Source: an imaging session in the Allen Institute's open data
# The picture the cortex saw and the mouse ignored

A mouse runs on a disc and watches a photograph flash on and off. When the photograph is swapped for another, she brakes hard, licks a spout and earns a drop of water. She does this for seven of the eight pictures in her set. For the eighth she never does. It arrived 34 times in an hour, and 34 times she ran straight past the reward.

Her primary visual cortex had no such gap. Some 300 of the recorded neurons answered that picture, and the population signalled clearly when it was new. The session therefore separates two things that usually go together: a change that the cortex registers, and a change that the animal acts on. It offers one possible reason why a signal can be present and still go unused. It also shows that a deep hush, which follows most changes in this cortex, is closely tied to the animal's own response.

## The circuit and the task

Primary visual cortex receives its main input from the thalamus in layer 4. Layer 4 drives layers 2 and 3, which talk to other cortical areas and to layer 5, a main source of output to the rest of the brain. Neurons along this route adapt: they answer a repeated picture less than a fresh one. Adaptation can serve as a short memory, since a new picture finds rested synapses and evokes a larger response. A model built on depressing synapses reproduces both the neural responses and some of the uneven performance of mice in this task (Hu and colleagues, 2021, PMC8480767).

The mouse was a six-month-old female in the training phase of the Allen Institute's change-detection task. Pictures appeared for 250 ms every 750 ms, and none was omitted. A premature lick restarted the wait, as happened on 249 of 561 trials. Five minutes of grey screen came before and after the task, and a short film came last. She was a tireless runner, moving for 94% of the session at a median 58 cm/s.

Excitatory and inhibitory neurons alike carried the fast calcium sensor jGCaMP8s, tethered to ribosomes so that its light comes mostly from cell bodies (Grødem and colleagues, 2023, PMC9899252). The recording holds 3,713 neurons in a column 400 µm wide, at eight depths from 42 to 316 µm, each sampled 9.5 times a second. Unless marked otherwise, everything below comes from this one session.

## 1. One picture never triggers the response

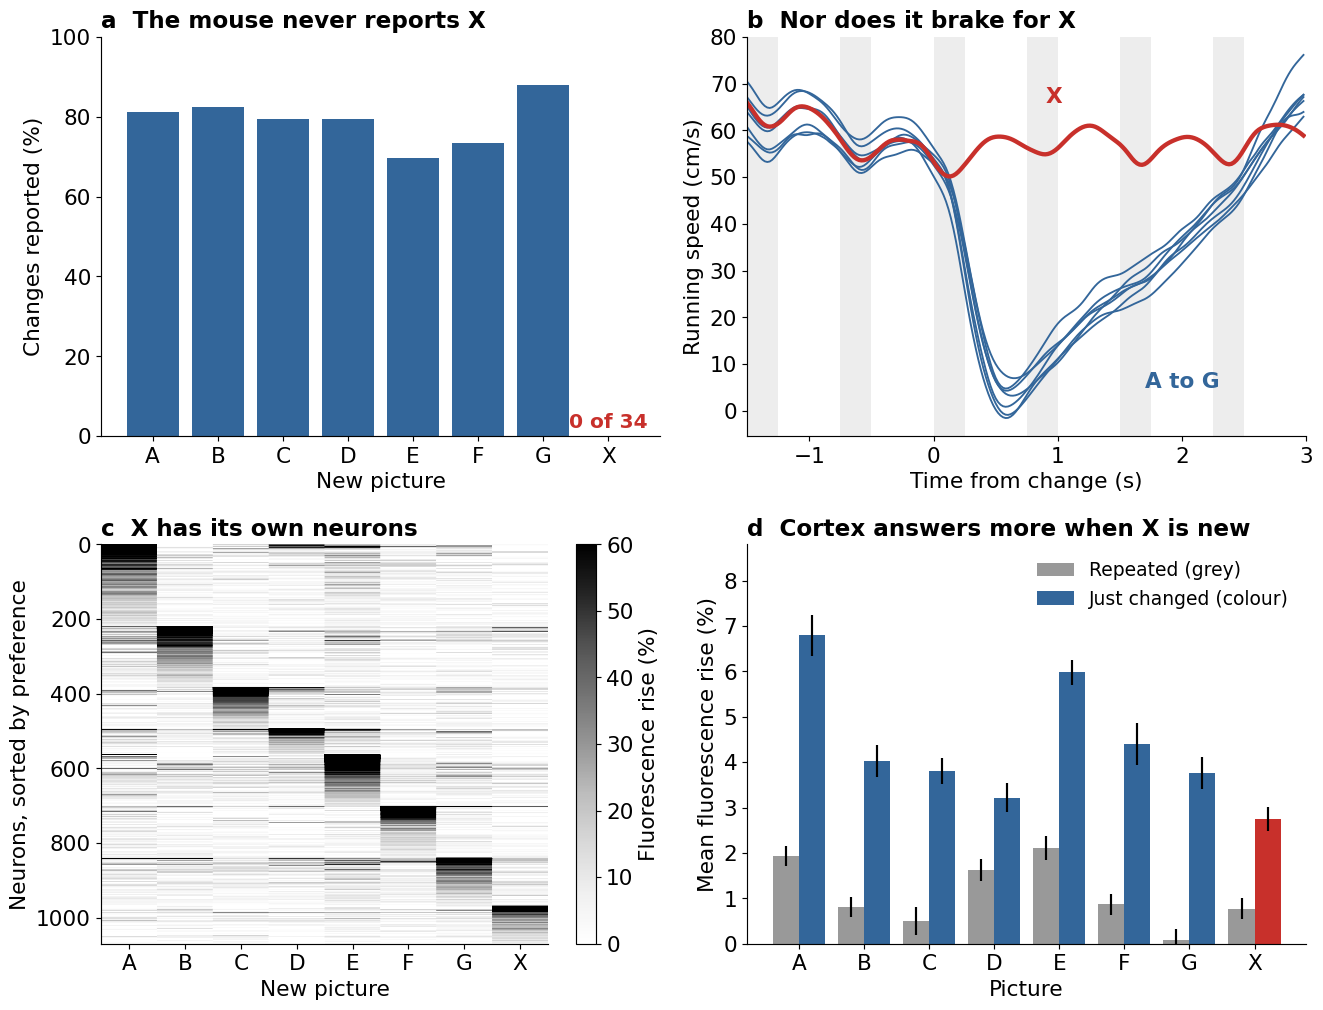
Call the ignored picture X (number 36 in the Institute's catalogue) and the others A to G. The mouse reported 185 of 234 changes to A to G, between 70% and 88% for each picture, with a median delay of 0.53 s. She licked on only 3 of 39 sham changes. Her legs answered well before her tongue. She began to brake about 140 ms after a change, and her mean speed fell from 57 to 4 cm/s.

After a change to X she never licked within 1.5 s and never braked. Her speed was 57 cm/s before and 58 cm/s after. The failures were spread across the hour and followed all seven other pictures. They were not spells of lost interest, since she had reported the preceding change 79% of the time. The gap also ran in one direction only: she reported 25 of 34 changes away from X.

She probably saw X. Her running slowed a little in time with every flash, and this ripple stayed locked to the screen deep into a series of X flashes, at 8 cm/s from crest to trough against 6 cm/s for other pictures. What X lacked was the power to set off the stop and the lick. One-way differences in detectability are known in this task (Hu and colleagues), but here the difference was absolute.

## 2. The cortex registers X, and registers that it is new

Each newly arrived picture clearly excited 8% to 16% of the neurons. In all, 45% answered at least one picture, against 2% expected by chance, and just over half of those answered only one. X excited 307 cells and the other pictures 353 to 606. Strongly driven cells reached half their peak in about 80 ms for X and 55 to 70 ms for the rest.

The population also adapted to X. Its fluorescence rose by 2.8% when X was new and by 0.8% when X was repeated. For the other pictures the averages were 4.5% and 1.1%; stray screen light lowers all four values by up to a point. X gave the smallest fluorescence response of the eight, but in spiking inferred from that fluorescence it ranked fourth. By this second measure a new X evoked twice the activity of a repeated X, compared with 1.5 to 1.9 times for the others.

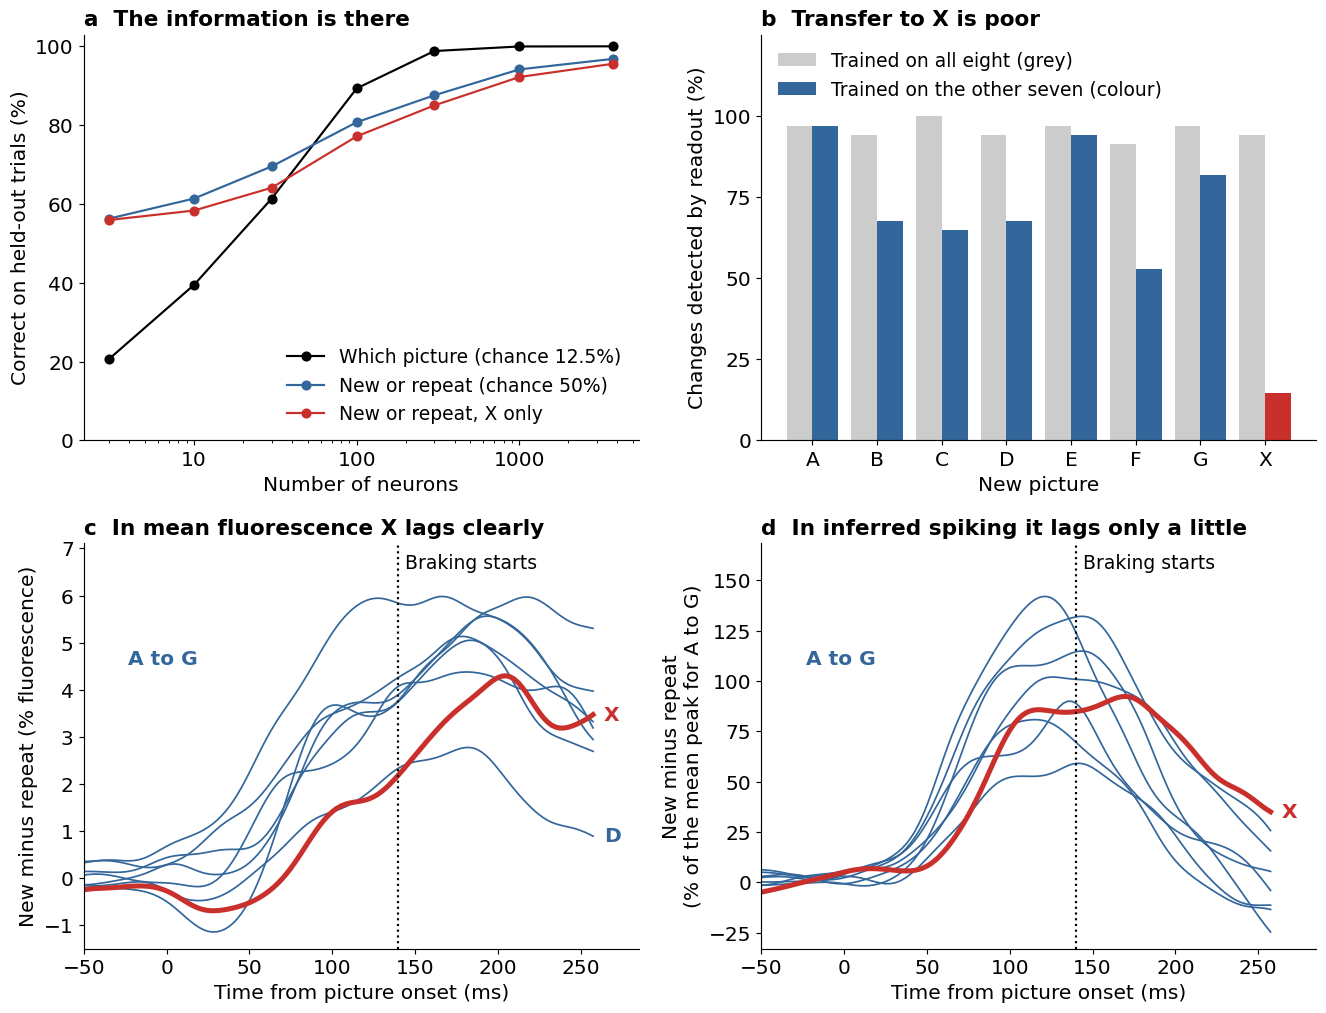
A weighted sum of the cells' responses in the first 250 ms, judged on trials it had not been trained on, shows what a downstream neuron could learn. Naming the picture was easy. Thirty random cells were right 61% of the time, 100 cells 89% and 300 cells 99%. Telling new from repeated took more cells: 100 gave about 80%, 1,000 about 95% and the whole population 97%. The whole population caught 32 of the 34 changes to X and mistook only one of 34 repeats of X for a change.

The information that the mouse needed was thus present in this one column. The likely source is ordinary adaptation, acting separately on the inputs that each picture uses.

## 3. The change signal for X is the least like the others

If adaptation is specific to each picture, so is the extra response that marks a change. A circuit that has learned to listen for some pictures need not hear another. The population behaved this way. A readout trained on seven pictures and then given the eighth caught 53% to 97% of changes when the eighth was one of A to G. When it was X, the readout caught 5 of 34. The count varied from 1 to 11 with the measure of activity, but X always came last, even in the first 146 ms, before braking had taken hold.

X did not use a private set of neurons: 63% of its cells also answered another picture, against 68% to 86% for the rest. What differed was the pattern of the extra response across cells. For each of A to G, it overlapped modestly with those of the other pictures, with mean correlations of 0.06 to 0.20. For X the correlation was about zero.

The extra response to X was also the slowest. In mean fluorescence it reached half its peak at 139 ms, against 64 to 106 ms for the others. In inferred spiking, however, it took 85 ms against 63 to 78 ms, and was nearly complete when braking would normally start. So short a delay is unlikely to explain the failure by itself.

Other observations limit this account. Picture D had an extra response about as weak as that of X, and those of B and F overlapped only a little more with the rest, yet the mouse reported all three on 74% to 82% of changes. And the readout that had never met X still scored a new X above a repeated X in 90% of comparisons. The signal was there but fell short of the threshold.

My guess is that the gap maintains itself. Suppose the synapses that turn visual activity into braking are strengthened by reward. Pictures with similar change signals would help one another to be learned. X gets little help, so it starts below threshold, earns no water and never gains strength. This is a hypothesis drawn from one exceptional picture, and the cause could run the other way: reward may have made the other seven signals alike. X may also be unusual in contrast or fine detail, or the mouse may rely on a part of the visual field that this column does not cover.

## 4. Ordinary errors are not failures of the early visual response

The 49 misses of pictures A to G were a different kind of error. On 24 of them the mouse licked just too late, and she braked on 34 of the 48 on which she had been running. The cortex signalled the change on 47 of the 49. Its early response was, if anything, larger on misses than on hits (5.3% against 4.4%), perhaps because prompt braking cuts it short. The pattern across cells predicted the outcome poorly. It ranked a hit above a miss 52% of the time in fluorescence and about 65% in inferred spiking, where chance is 50%.

False alarms were mostly not phantom changes either. The 193 repeated flashes that drew a lick evoked a smaller mean response than other repeats, and overall they looked no more like changes. A minority may be exceptions, since 8% crossed the readout's threshold against 1% of ordinary repeats. Most of the trial-to-trial variation in her choices probably arose beyond this column, in the timing and readiness of the action.

## 5. A busy, broadly tuned band lies between two quieter ones

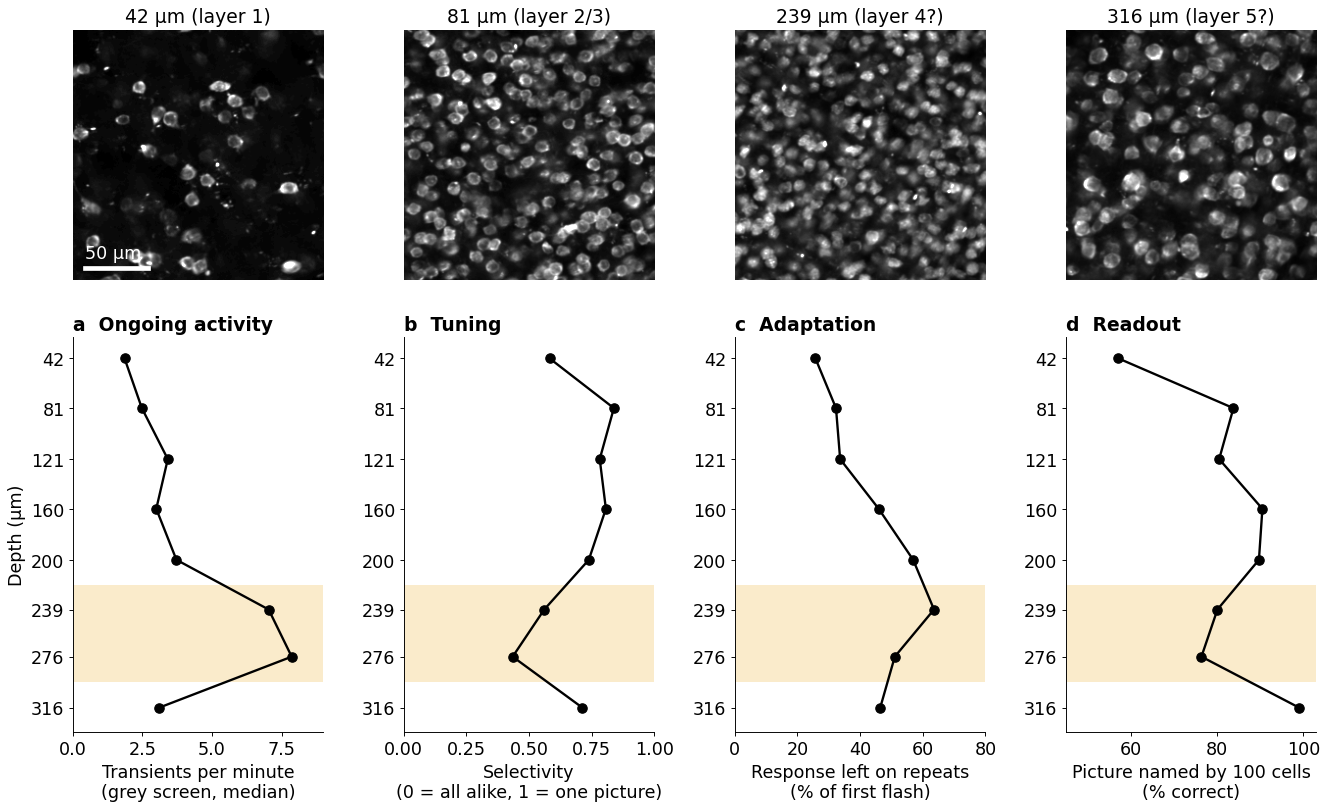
The column was far from uniform. At 239 and 276 µm lay a band of tightly packed cells that behaved unlike those above and below. On the grey screen they produced a median 7.3 large calcium transients a minute, against 2.9 at 81 to 160 µm and 3.1 at 316 µm. The difference held among cells recorded with equal noise.

The band was also less choosy. On a scale where 0 means equal activity for all pictures and 1 means activity for only one, its responsive cells scored 0.50, against 0.81 at 81 to 160 µm and 0.71 at 316 µm. Fully 78% of its cells answered at least one repeated picture, compared with 26% in those upper planes, though about 60% did so at 200 and 316 µm.

Adaptation was strongest near the surface. With repetition, cells at 81 µm kept 32% of their first response to a preferred picture, and cells at 239 µm kept 64%, or 47% among those picked for a clear first response. The band as a whole did not stand out, since cells at 200 and 316 µm kept about as much as those at 276 µm. Series of X flashes, free of braking and reward, showed a weaker gradient, with nearly all of the loss complete by the second flash. Among the most strongly driven cells the gradient was also slight, so it comes mainly from weak responses that persist at depth and disappear higher up.

The deepest cells were the most informative. Two thirds answered a new picture, the largest share at any depth. A hundred neurons at 316 µm named the picture 99% of the time, against about 76% to 90% at the depths from 81 to 276 µm, and 57% in layer 1. Their cell bodies were also larger, about 12 µm across against 10 µm at 239 µm.

Cell size and packing suggest that the band is layer 4 and the deepest plane the top of layer 5, although the stated depths are shallow for those layers and no marker confirms it. If so, steady thalamic drive would explain the busy band. Depressing synapses and a firing threshold would then turn its broad, persistent signal into a sparse one that favours new pictures. Some mixing of light between tightly packed neighbours could exaggerate the band's breadth.

## 6. When the mouse stops, the column falls quiet

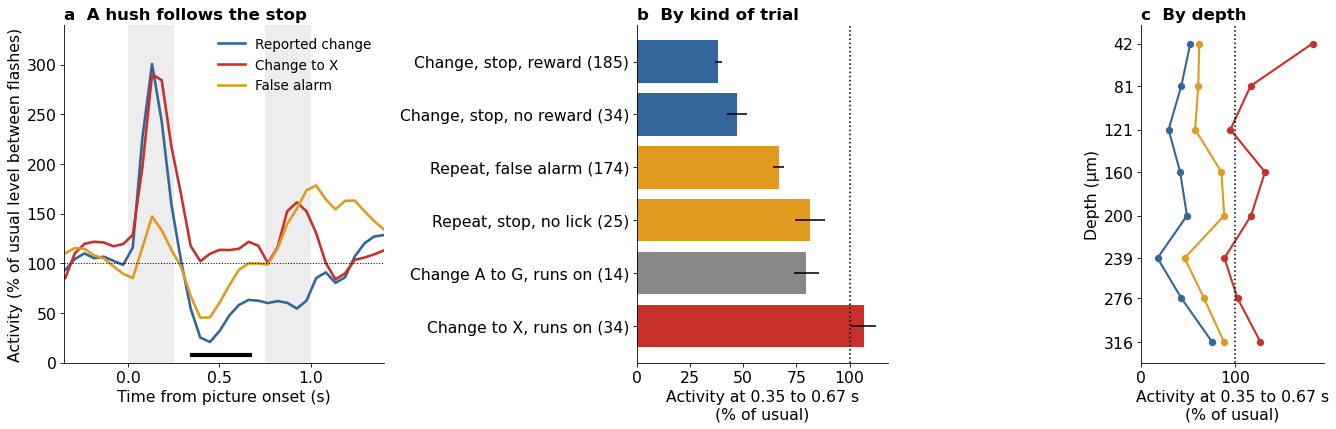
After a reported change, the burst of activity gave way to a hush. Between 0.35 and 0.67 s, inferred spiking fell to 38% of its usual level between flashes. It fell most at 239 µm (to 18%) and least at 316 µm (to 76%). Fluorescence itself fell mainly in the busy band, and not at all in the top two planes. Across trials with a lick, 27% of neurons were suppressed and 5% excited.

Exhaustion after a strong response cannot be the whole cause. A change to X evoked a burst of similar size in inferred spiking, the mouse ran on, and activity stayed at 107%. Nor did the hush need water, since activity fell to 47% when she stopped for a change but earned nothing. It did not need a lick: on 11 of those stops she never licked, and activity fell to 38%. It did not even need a change, as stops for false alarms brought it down to 67%.

The suppression reached the next flash. After a reported change, the cells tuned to the new picture gave only 43% of their normal response to a repeat. After a change to X they gave 94%. Much of what looks like deep adaptation on the second flash therefore accompanies the animal's action and reward.

Movement of the brain is an unlikely cause. During false alarms the raw fluorescence of the busiest fifth of cells fell by 3% to 4%, while that of the quietest fifth barely moved. Low speed is probably not the cause either, because activity between flashes was higher in slow running than in fast running.

Yet braking alone does not explain it all. Stops on a repeated picture without a lick, many of them incomplete, lowered activity only to 81%, and changes to A to G that she ran through lowered it to 80%. Fifteen stops on the grey screen gave no reliable fall. The hush was deepest when a change and a stop came together. Visual cortex is known to carry strong movement signals (Bimbard and colleagues, 2023, PMC9905016), and here 100 cells predicted 57% of the variance in running speed during the task and a third on the grey screen. My guess is that the committed stop briefly withdraws drive from the thalamus, which would explain why the presumed input layer is hit hardest. A blink or eye movement could contribute, and the eyes could not be checked.

## 7. Without pictures, the picture groups leave only a faint trace

On the grey screen, with the mouse still running, the median neuron produced 4.1 large transients a minute, compared with 7.0 during the task. A typical transient raised fluorescence by about 70%, and the clearest ones lost half their height in about 0.2 s. The intervals between them were about as irregular as random events. The busiest tenth of the cells produced 29% of the transients, and 14% of cells produced fewer than one a minute. Cells kept their rank in activity across the hour, with a correlation of 0.81. Quiet did not mean blind: the film reliably modulated at least 77% of all neurons, including most of those that no new picture had clearly driven.

Neurons fluctuated almost independently, but those that preferred the same picture were slightly more alike. Before the task their correlation was 0.023, against 0.016 for cells with different preferences. After the task the values were 0.013 and 0.008. An excess of 0.004 remained in both periods once running, shared activity and distance were accounted for, so the hour of viewing did not strengthen it. The excess for the cells preferring X was among the largest, so the ignored picture does not lack a coherent group.

No group ever lit up as if its picture had just arrived. The largest spontaneous rise in any group's mean fluorescence was about 16%, similar to its response to a repeat, whereas a new picture typically evoked 34% to 46%. The twenty strongest spontaneous patterns captured only 3% to 4% of the differences between pictures, against 1% by chance. This agrees with other work in which signals of internal state lie largely apart from the code for images (see Bimbard and colleagues). The faint overlap probably reflects shared inputs or connections between similarly tuned cells.

## What the session adds

This column delivered an accurate, sparse report of each picture and of whether it was new. Part of the change signal was common to all pictures, but they shared it unequally. The one picture whose signal overlapped least with the rest was the one the mouse never acted on. The recording cannot show that the first fact caused the second, but the idea yields a prediction. If she later learns to report X, its cells in visual cortex need hardly change, because what is missing may be a downstream circuit that listens to them.

